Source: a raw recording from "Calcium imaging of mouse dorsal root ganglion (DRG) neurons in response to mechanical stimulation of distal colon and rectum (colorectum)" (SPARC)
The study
The authors image whole mouse dorsal root ganglia (DRGs, T12 to S1), still connected to the colorectum ex vivo, to characterise how colorectal sensory neurons respond to mechanical stimuli (distension, mucosal shear) and to chemicals (acidic hypertonic solution, inflammatory soup), and where these neurons lie.

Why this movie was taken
It is one of many recordings, not chosen for what it shows. It films the L5 DRG of a male mouse, 14.8 weeks, saline group; the stimulus, read from the file name, is fluid flow along the colorectal lining. VGLUT2 sensory neurons express GCaMP6f (brighter when calcium rises); only a small share of a ganglion's neurons serve the colon. Top: widefield fluorescence, reduced in size. Bottom: the same field, aligned, showing each spot's rise over baseline relative to its surroundings (black none, white 4%), lightly smoothed. This hides field-wide changes; focus shifts, movement or debris can light it up, and rings or crescents are probably dust. 175 frames cover about 35 s (about 0.2 s apart, timing inferred from this mouse's other recordings); one frame in 12 was kept, so brief events can be missed. Stimulus onset and scale are not recorded.

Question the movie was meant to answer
Do any neurons in this ganglion change calcium during mucosal shear, and if so, which, when and where?

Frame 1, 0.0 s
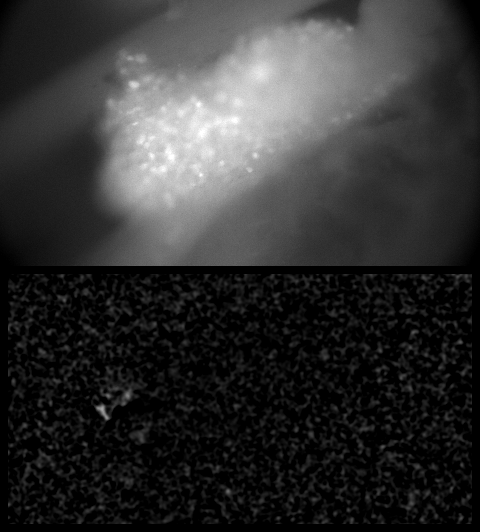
The L5 ganglion holds the cell bodies of sensory neurons whose single axon splits, one branch running to peripheral tissue and the other through the dorsal root to the spinal cord. When fluid shear deforms a mucosal ending, mechanically gated channels should depolarise it. Spikes travelling past the ganglion can then invade the soma and open voltage-gated calcium channels, and GCaMP6f reports that entry as a rapid rise with a slower decay. In other mouse work, colorectal afferents arise mainly from the thoracolumbar and L6–S1 ganglia, so L5 probably contains few, and a largely silent ganglion would be unsurprising.

At this moment the ganglion looks mostly at rest. Many VGLUT2 neurons glow steadily, most densely toward one end, but their brightness mixes reporter level, resting calcium and focus, so it does not show firing. The activity map is near noise except for a ragged patch at the margin of that crowded end, with a fainter one just inside. The patch is irregular and borders a dark strip, which suits a small tissue shift or passing debris better than a round soma, although a calcium rise in a neuron there remains possible. Nothing yet ties it to shear, whose onset is unknown.

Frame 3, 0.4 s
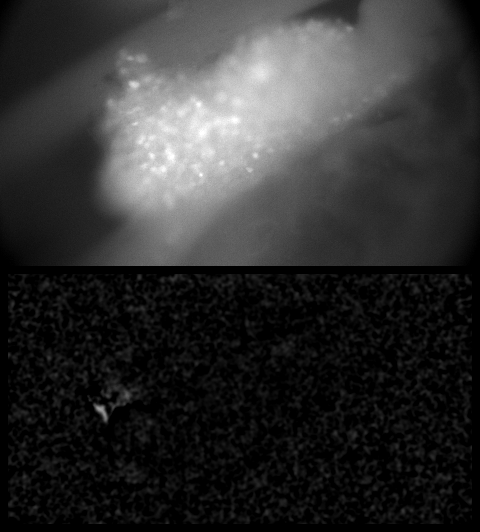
No VGLUT2 neuron starts a new calcium rise over this interval, and the bright cell bodies look unchanged. If fluid is already moving along the colon lining, it has not yet driven detectable spiking into these L5 somata.

The ragged margin patch persists in the same place and becomes slightly more elongated, still bordered by the dark strip. A neuron that had just fired could stay bright this long, because GCaMP6f signal in a soma often outlasts the spikes by hundreds of milliseconds. However, the wedge shape and the adjoining loss of signal still fit a slight displacement of the ganglion's edge better than calcium filling a round cell body.

The fainter patch among the somata just inside that edge fades almost into the background by 0.4 s. This could be the tail of a small transient that began before recording, but it is weak and its onset was not seen, so tissue or focus settling is equally plausible.

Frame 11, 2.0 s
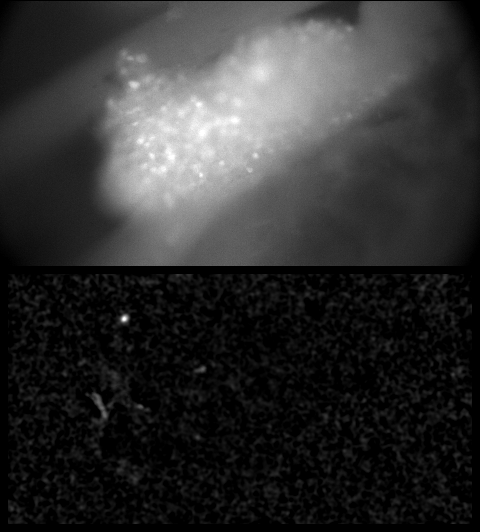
Two VGLUT2 neurons, and probably a third, raise their calcium almost together. The clearest sits in the small cluster of somata projecting from the crowded end: it is silent at 1.0 s, just detectable at 1.2 s, bright by 1.4–1.6 s and near its plateau by 2.0 s. Its compact, round shape, fixed position and quick climb fit a soma invaded by a short train of spikes, with calcium entering through voltage-gated channels faster than it is cleared. The rise is under a tenth of resting brightness, too small to see directly in the fluorescence.

A second neuron, among the crowded somata, starts within about 0.2 s of the first and reaches roughly half its size by 1.4 s. A fainter spot near the far border of the ganglion appears at 1.0 s, peaks near 1.6 s and is almost gone by 2.0–2.2 s, as a few spikes would leave it.

Near-simultaneous onsets in separated cells favour a common input such as the start of shear, but with an unknown stimulus time, coincidence or afferents serving another tissue remain possible. The margin patch narrows to a thin strip only from about 1.6 s, after these rises began, so movement there does not explain them.

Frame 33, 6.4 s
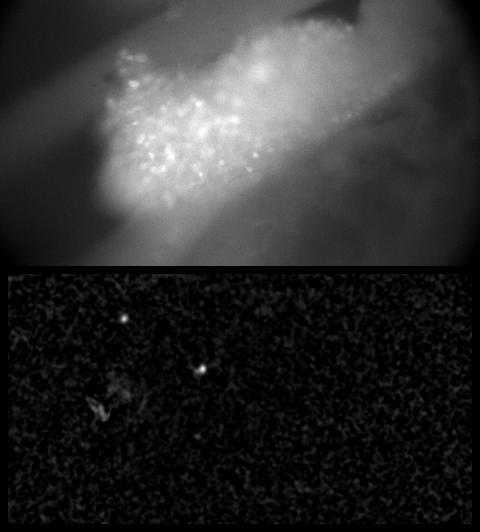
The second VGLUT2 neuron now climbs to a full response beside the first, and their calcium follows different time courses. After its initial step at 1.2–1.4 s it pauses until about 2.0 s, then rises again to a plateau by about 3.0–3.2 s and is still there at 6.4 s. Such a stepped climb suggests calcium accumulating over repeated spikes rather than one brief burst. In DRG somata of a similar preparation, GCaMP6f usually returns to baseline within 1–2 s of a spike (PMC6513768), so a plateau lasting seconds points to continued firing. Its dim tail could be an adjoining cell or scattered light.

The first neuron holds its plateau until about 4 s, then loses about a third of its signal by 6.4 s, probably because its firing has slowed or adapted.

A very weak spot near the lower edge of the crowded somata builds between about 3 and 5.6 s and sags again by 6.4 s, a possible minor responder.

The two main cells began together, which fits a shared shear input, but without a known onset, coincidence remains possible. The margin patch keeps changing shape without becoming soma-like, so it still looks like movement.

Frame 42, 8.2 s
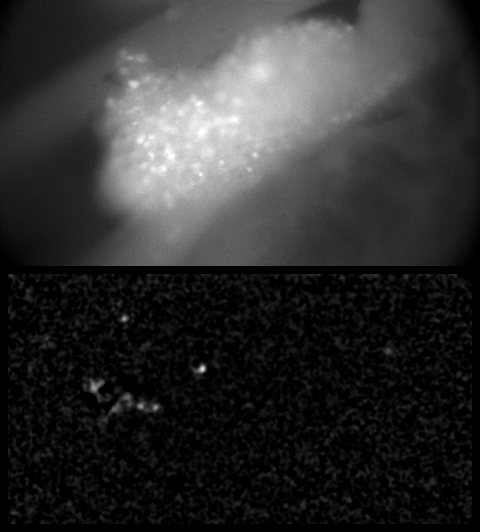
The first two responding VGLUT2 neurons diverge while two other sites become active. The first, in the projecting cluster, keeps dimming through 8.2 s, as expected if its firing has slowed and pumps and buffers are clearing calcium faster than it enters. The second stays near its peak with no clear decay, so it probably still fires, although a lasting focus shift could also hold it up.

Near the far border, beside a sparse row of somata, the spot that flickered at about 1–2 s returns by 7.4–7.6 s and persists to 8.2 s. Recurrence at one fixed place makes a small calcium rise in a neuron there more credible, though it is weak.

Near the crowded margin, most of the round spots at 8.2 s are probably not new responders: they brighten and fade with the edge patch within fractions of a second, too fast and synchronised for somatic calcium clearance. The innermost spot behaves differently. It starts to rise by about 8.0 s, when its neighbours have nearly vanished, and brightens steadily to 8.2 s, so a neuron there is probably beginning to fire.

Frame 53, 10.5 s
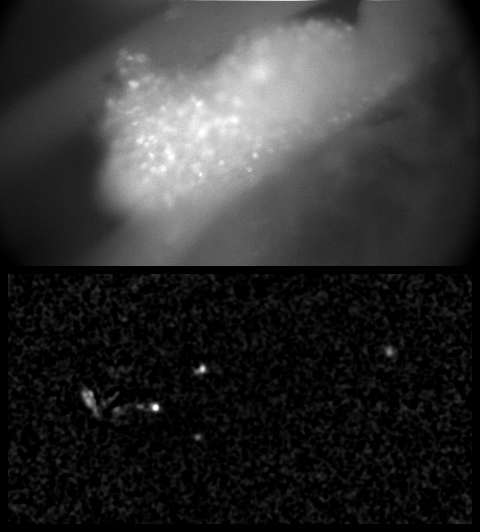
A further VGLUT2 neuron completes its rise among the densely packed somata while the first responder recovers. This innermost spot, already climbing at 8.2 s, reaches most of its height by 8.6 s and a plateau by about 9.3 s, staying bright to 10.5 s even when the margin patch and neighbouring spots nearly vanish. A climb spread over a little more than 1 s, slower than the first neuron's onset, fits calcium adding up over a train of spikes; the hold then suggests that firing continues.

The first neuron falls to less than a third of its peak by 10.5 s, so clearance now outpaces entry, probably because firing has slowed or stopped. The second stays high. The third candidate, near the far border, strengthens further and is now more credible. The weak spot near the lower edge of the crowded somata, dim at 8.2 s, also returns by 9.1 s and grows to 10.5 s, perhaps a weak responder.

The newcomer starts about 7 s after the first two neurons, so it does not share their onset. That could reflect a higher threshold to shear or independent spontaneous firing; without a stimulus time, neither can be excluded.

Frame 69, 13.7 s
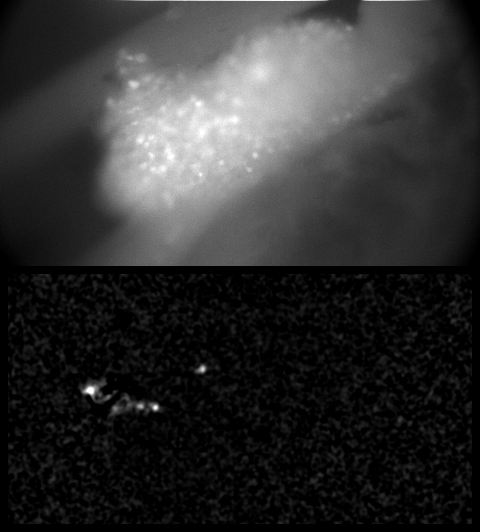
The L5 responders are now mostly recovering, with no convincing new recruit. The third candidate, near the far border, holds until about 11 s, then fades and is near noise by about 12.7 s. The weak spot near the lower edge of the crowded somata disappears over much the same period. Gradual decay in a fixed place, over about 1.5 s, fits calcium being pumped out and buffered after firing stops, so both are more credible as small responses, though slow focus drift could mimic this.

The second neuron stays elevated, only slightly below its peak. The neuron that switched on at 8.6 s begins to dim at about 11 s and has lost roughly a quarter of its signal by 13.7 s, probably as its firing slows. The first reaches baseline by about 12–13 s, so these cells are not switching off together. If shear is driving them, their adaptation differs.

Beside the 8.6 s neuron, a round spot has vanished by 10.9–11.1 s, then returns and strengthens as the margin patch brightens and changes shape. That shared change still favours movement, although a neuron firing there cannot be excluded.

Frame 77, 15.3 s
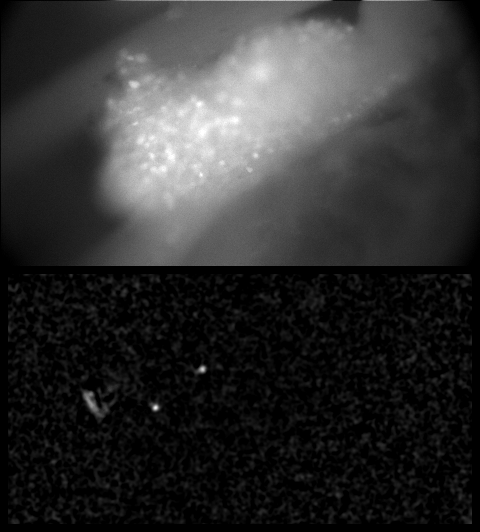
Two L5 VGLUT2 neurons still hold raised calcium, and no new one joins them. The second responder sags only slightly, so it has now stayed high for about 12 s. A single short burst should have decayed by then, since GCaMP6f in DRG somata usually recovers within 1–2 s (PMC6513768), so continued firing is the likeliest explanation, although a lasting focus shift on this bright cell remains possible.

The neuron that switched on at 8.6 s dims by a further quarter by 14.5–14.7 s, then recovers part of that loss at 15.1–15.3 s. Renewed spiking could do this, but the rebound coincides with the margin patch collapsing into a slanted strip, so movement or a changed local background may contribute. The overall trend since about 11 s is still downward.

The round spot beside it goes the other way, nearly vanishing between 14.7 and 15.1 s along with the band reaching toward the margin. That abrupt, shared loss is too fast for somatic calcium clearance and supports movement, not firing, there.

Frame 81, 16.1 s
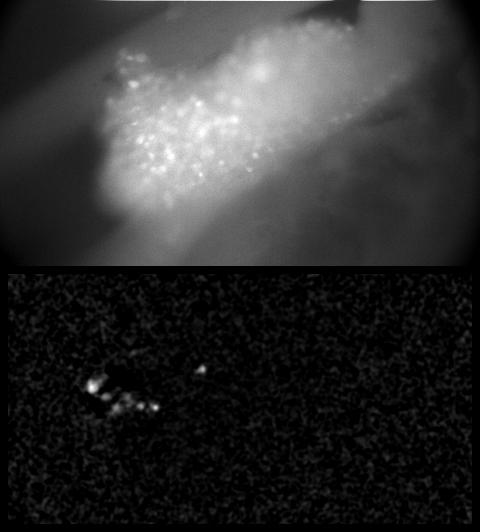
No new L5 VGLUT2 neuron convincingly joins the response, and the two established responders keep raised calcium, though both are lower than at their peaks. The second responder has slipped about a fifth below its plateau by 16.1 s, an early hint that its firing may be easing.

A chain of round spots between the margin and the 8.6 s neuron returns by 15.9 s and strengthens by 16.1 s, just as the margin strip becomes a blob flanked by signal loss. Several neurons firing together could brighten this fast, but these spots have appeared and vanished with the patch before. Movement at the ganglion's edge, perhaps from bath flow or traction on the nerve, remains likelier.

The 8.6 s neuron keeps its partial rebound to 15.9 s, when the neighbours have already returned, and dims only slightly by 16.1 s. Its signal therefore does not simply mirror theirs. A changed background can explain only part of the rebound, so a little extra firing or a small movement of the cell itself stays possible.

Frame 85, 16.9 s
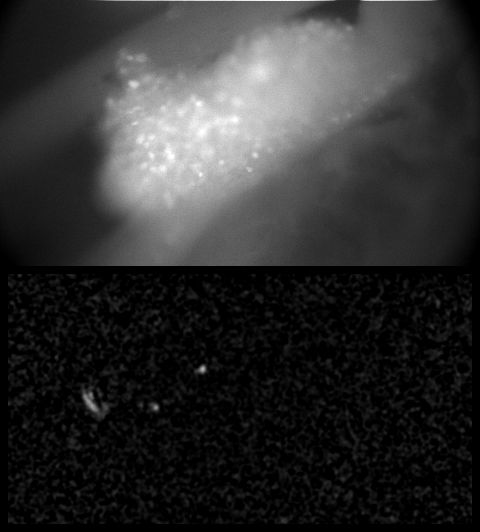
Two L5 VGLUT2 neurons still hold raised calcium and no new one joins, so the lasting response remains confined to very few cells. The second responder is little changed from 16.1 s, somewhat below its plateau but still high more than 15 s after it began to rise, which fits continued firing, with a lasting focus shift not excluded.

The chain of round spots near the margin holds until 16.5 s, weakens at 16.7 s and is almost gone by 16.9 s, as the margin blob becomes a slanted double strip and the flanking signal loss fills in. Somata emptying calcium independently would not be expected to recover together in about 0.4 s, so whatever moves at the edge has probably shifted back.

The 8.6 s neuron resumes its decline, losing nearly a third of its signal between 16.1 and 16.9 s. It falls both while the neighbours are bright and as they vanish, so slower firing with calcium clearance explains it better than a changing background.

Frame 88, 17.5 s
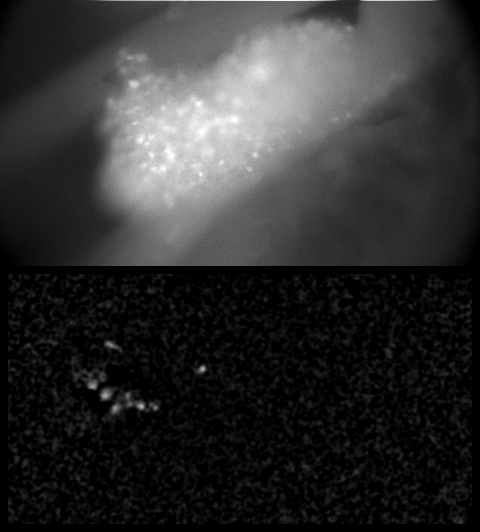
The edge of the L5 ganglion's crowded end is disturbed again, and no VGLUT2 neuron convincingly starts firing. Between 17.1 and 17.3 s the bright margin strip gives way to loss of signal while the chain of round spots returns together, then holds to 17.5 s. Such paired gain and loss suits displaced tissue or passing debris better than calcium entry, which should brighten somata without darkening nearby edges. The outermost spots also lie along or just outside the visible margin, where no distinct soma stands out. Synchronous firing in the inner cells cannot be excluded.

A short, slanted streak emerges toward the projecting cluster by 17.5 s; its shape and timing suggest the same disturbance.

The second responder drops only slightly through this, so the disturbance looks local and its sustained calcium reading stands. The 8.6 s neuron, the innermost spot, keeps losing signal at much the same pace and is now dimmer than the spot beside it. Because its decline began earlier and continues across the change at the margin, calcium recovery remains the best reading.

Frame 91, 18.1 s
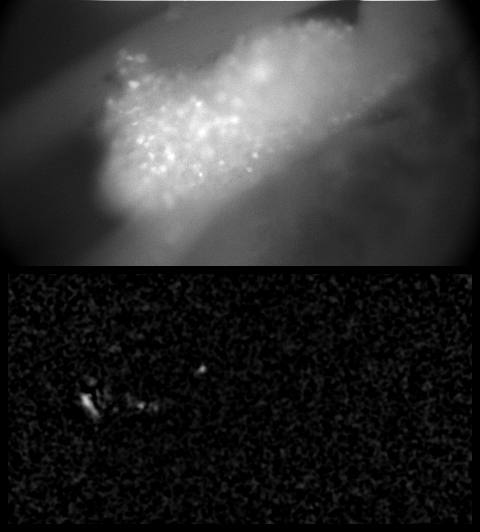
The disturbance at the ganglion's crowded end reverses, and no VGLUT2 neuron convincingly starts firing. The chain of round spots near the margin largely holds to 17.7 s, its outer members collapse by 17.9 s as a bright slanted strip replaces the signal loss beside it, and they fade further by 18.1 s; the streak toward the projecting cluster goes too. Somata clearing calcium would not empty together in about 0.2 s or hand their signal to an edge. The strip lies along or just outside the visible margin, where no soma is apparent, so shifting tissue or debris remains likelier.

The innermost pair of spots outlasts the rest of the chain. The inner of the two is the 8.6 s neuron, now down to about a quarter of its peak and still falling, as its calcium clears. The brighter one is its neighbour, which lies over a visible soma but has repeatedly risen and vanished with the margin, so it cannot be read as firing.

The second responder has begun a slow decline from its long plateau, without following the margin, so its firing may be easing.

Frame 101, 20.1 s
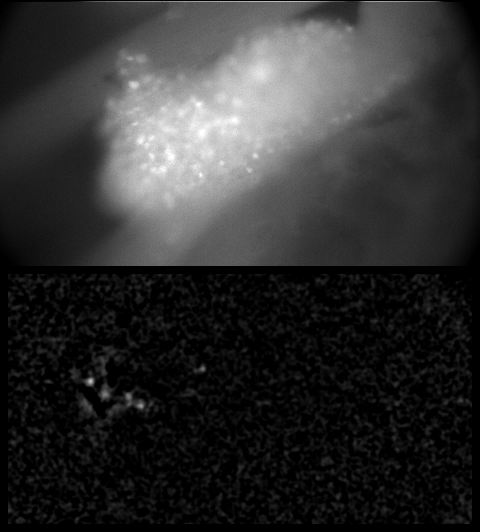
The second L5 VGLUT2 responder is now clearly recovering, after staying high for about 15 s. Its soma, already below its plateau at 18.1 s, dims further in place to 20.1 s, to less than half on the activity map, without following the back-and-forth at the margin. Calcium clearance now outpaces entry, probably because firing has slowed, so pure slow clearance of one early burst becomes still less likely as the cause of the long plateau. A slow focus change could mimic this.

The 8.6 s neuron is nearly back to baseline by 20.1 s, completing a decline that began at about 11 s.

At the crowded margin, the bright strip and the round spots around a dark band swap places repeatedly, within 0.2–0.4 s. Somata cannot load and clear calcium that fast. The somata just inside keep their positions relative to the rest of the ganglion, so loose or out-of-focus material at the edge, moved perhaps by pulsatile flow, fits better than the ganglion itself shifting. The bright spot beside the 8.6 s neuron stays on through every swap; retained calcium in that soma is possible, but it earlier switched with the margin. No new neuron convincingly joins.

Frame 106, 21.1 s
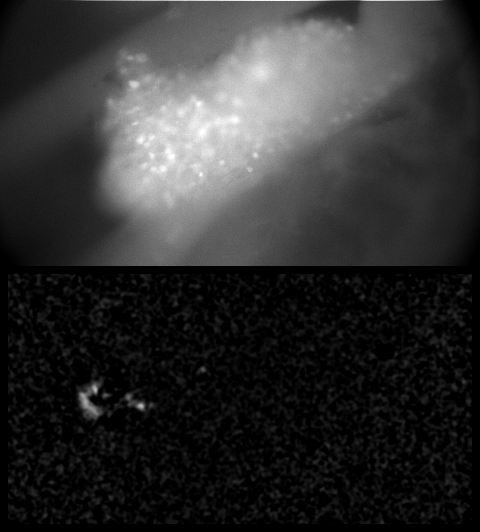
The second L5 VGLUT2 responder loses a little more signal to about 20.5 s, then holds at a faint level to 21.1 s. A decline spread over several seconds, indifferent to the rapid changes at the margin, fits calcium pumps and buffers clearing the soma after firing slows, and a pause at a residual level could mean that some low-rate firing continues, though focus drift could mimic it.

The 8.6 s neuron stays near baseline. The brighter spot beside it remains fixed and elevated, varying only modestly as the margin patch appears and goes. Its brightness over a visible soma allows a real calcium load, but because it earlier rose and vanished with the margin, a lasting optical change there is at least as likely.

The margin changes state about every 0.4 s, which still suits movement at the edge, probably from flow, since the excised preparation has no heartbeat or breathing. With most frames omitted, the true rhythm may be faster. No new neuron convincingly joins.

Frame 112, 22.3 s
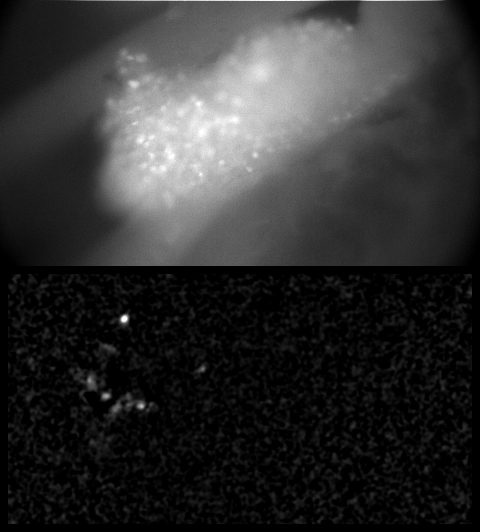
The VGLUT2 neuron in the projecting cluster fires strongly again, the clearest calcium rise of the recording so far. Its spot lies exactly where the first responder was, so it is very probably the same cell. The soma is silent at 21.5 s, faint at 21.7 s, bright by 21.9 s and near the top of the scale by 22.1–22.3 s, already exceeding its first response. That climb in about 0.6 s, in one compact fixed place, fits a spike burst opening voltage-gated calcium channels. Movement is a poor explanation, because the margin crescent looks much the same at 21.1 s without this signal as at 21.9 s with it. The cell had recovered and remained excitable. Renewed shear or spontaneous bursting could drive it, but no other neuron rises with it this time.

The second responder's decline has stalled at about half its plateau, perhaps from low-rate firing or a focus offset. The 8.6 s neuron is near baseline. The bright spot beside it stays elevated, while the outer spots at 22.3 s still follow the shifting margin.

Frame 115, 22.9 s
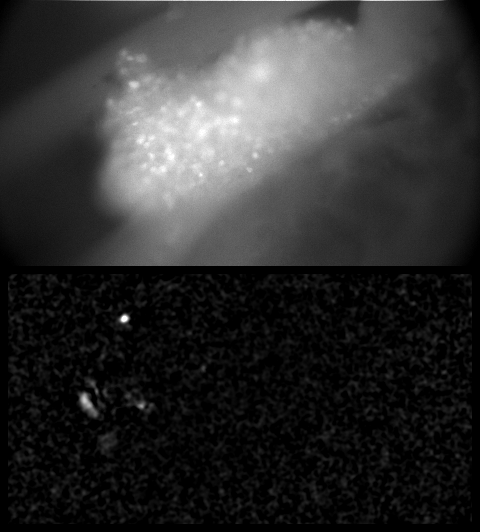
The neuron in the projecting cluster keeps its calcium high: its soma stays compact, fixed and near the top of the scale from 22.3 to 22.9 s. The underlying fluorescence still edges upward, from about 9.5% to nearly 11% above baseline, so calcium entry probably continues to outpace clearance about 1 s after the burst began. Its signal does not follow the margin change described next, which further supports real calcium entry.

At the margin, the outer round spots collapse between 22.5 and 22.7 s as a bright slanted strip replaces the dark gap, again favouring movement. The spot beside the 8.6 s neuron's site dims slightly with that swap. A broad, faint glow below the strip lacks a soma's shape and is probably part of the same displacement.

The second responder, which had held level until about 22.5 s, starts to fall again and is faint by 22.9 s. It retains some raised calcium, so its recovery is under way rather than complete.

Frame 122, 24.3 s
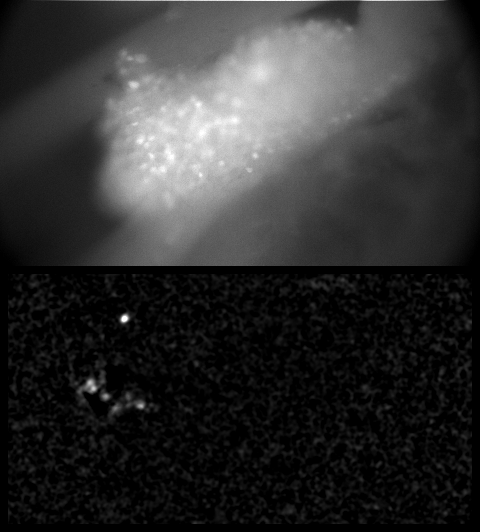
The neuron in the projecting cluster still holds a large calcium load, staying compact and fixed at a steady 10–11% above baseline through 24.3 s. More than 2 s after its rise there is no recovery. Since GCaMP6f in DRG somata usually returns to baseline within 1–2 s of a spike (PMC6513768), continued spiking is more likely than one brief burst.

The second responder fades almost into the noise by 23.7–24.3 s, so its slow recovery is nearly complete. The spot beside the 8.6 s neuron's site keeps a fixed, moderate signal as its surroundings change; retained calcium or a lasting optical change could explain it.

The round spots near the margin return together at 23.1 s, give way to an angled strip by 23.7 s, and reappear around the dark gap at 24.1–24.3 s. This repeated exchange still suits movement at the edge. The broad glow below is gone by 23.7 s, supporting its link to displacement.

A faint spot near the far border builds from about 23.1 s, is clearest at 23.7 s and fades by 24.3 s. It lies at the third candidate's site, so a small renewed burst there is likely.

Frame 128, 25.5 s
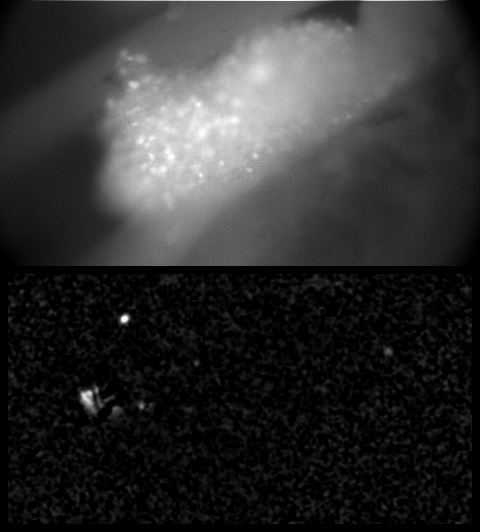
The neuron in the projecting cluster still carries a heavy calcium load more than 3 s after its rise. It stays compact, fixed and near its peak to about 25 s, with at most a slight dip by 25.5 s, so continued spiking still fits better than one brief burst.

A weak calcium rise starts again at the third candidate's site near the far border, emerging by about 25.1 s and growing to 25.5 s. Repeated small rises at one fixed place suggest intermittent low-rate firing. Another spot among the crowded somata is barely above noise at 25.3–25.5 s; it lies beside rather than on the second responder, whose own signal is almost back to baseline.

The round spots near the margin merge into a striped wedge by 24.9 s, which then barely changes, and the small shaking of the whole field stops too. The mechanical disturbance has therefore paused, so its roughly 0.4 s alternation is not constant. The spot beside the 8.6 s neuron's site dims by about a third over the same period, so a changed optical state may explain its loss as well as calcium clearance would.

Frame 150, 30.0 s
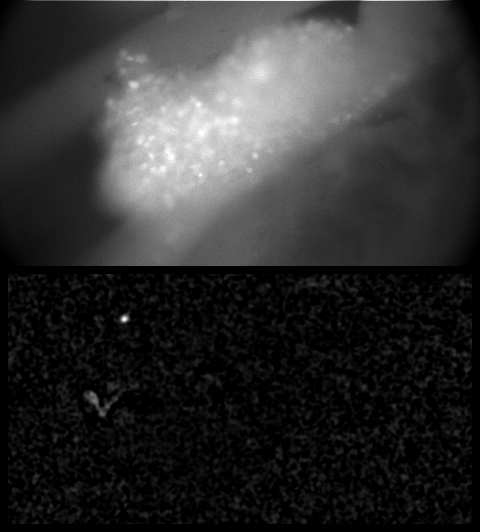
The neuron in the projecting cluster is slowly recovering. Its fluorescence leaves its plateau at about 25.5 s and has fallen by about a third by 30.0 s, although the soma still looks bright to about 28.6 s because its signal had been near the top of the scale. A plateau of almost 4 s followed by so gradual a decline favours repeated spiking that slows, over one brief burst.

The third candidate, near the far border, shows small calcium rises: the one present at 25.5 s peaks just afterwards and is nearly gone by 27.0 s, and another appears by 27.4–27.8 s, peaks near 28.6 s and is almost lost by 30.0 s. Recurrence at one fixed site makes intermittent firing the likeliest reading, though focus shifts could mimic it. The faint spot near the second responder at 25.5 s never grows, so it was probably noise.

The spot beside the 8.6 s neuron's site fades over 25.5–27.0 s and is gone by 27.8 s. The margin meanwhile holds a slowly fading V shape, so movement there seems to have stopped; the spot's loss fits the edge settling, though calcium clearance remains possible.

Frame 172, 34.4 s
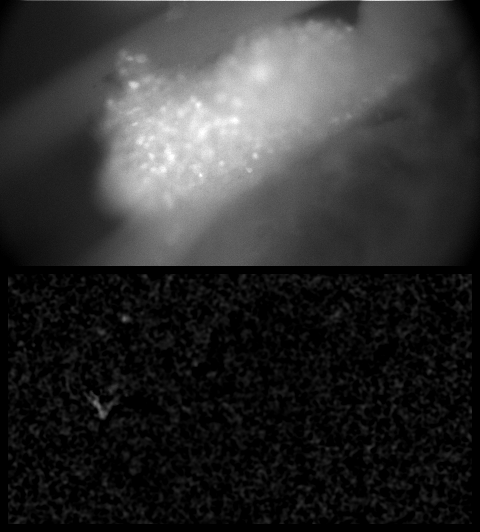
The neuron in the projecting cluster keeps recovering. Its soma is still bright at 30.8 s, then continues to dim in place to a faint spot by 33.6–34.4 s, at about a third of its peak. A smooth decline fits pumps and buffers clearing calcium while firing slows or stops. It takes far longer than the 1–2 s typical of GCaMP6f in DRG somata (PMC6513768), so sparse late spikes probably continue during it. The margin V changes only a little meanwhile, so movement there does not explain the decline, though slow focus drift could mimic it.

A different VGLUT2 neuron, in the far half of the ganglion but well away from the third candidate's site, shows a small transient. It appears at 32.2 s, is clearest at 32.6–33.0 s and has largely faded by 34.4 s. A rise within about 0.6 s and decay over 1–2 s in one fixed round spot fits a short burst. The third candidate itself stays at baseline after about 31 s.

Across the recording, only a few L5 neurons gave convincing rises. That fits sparse colonic input, but without a known stimulus onset, shear cannot be separated from spontaneous firing.

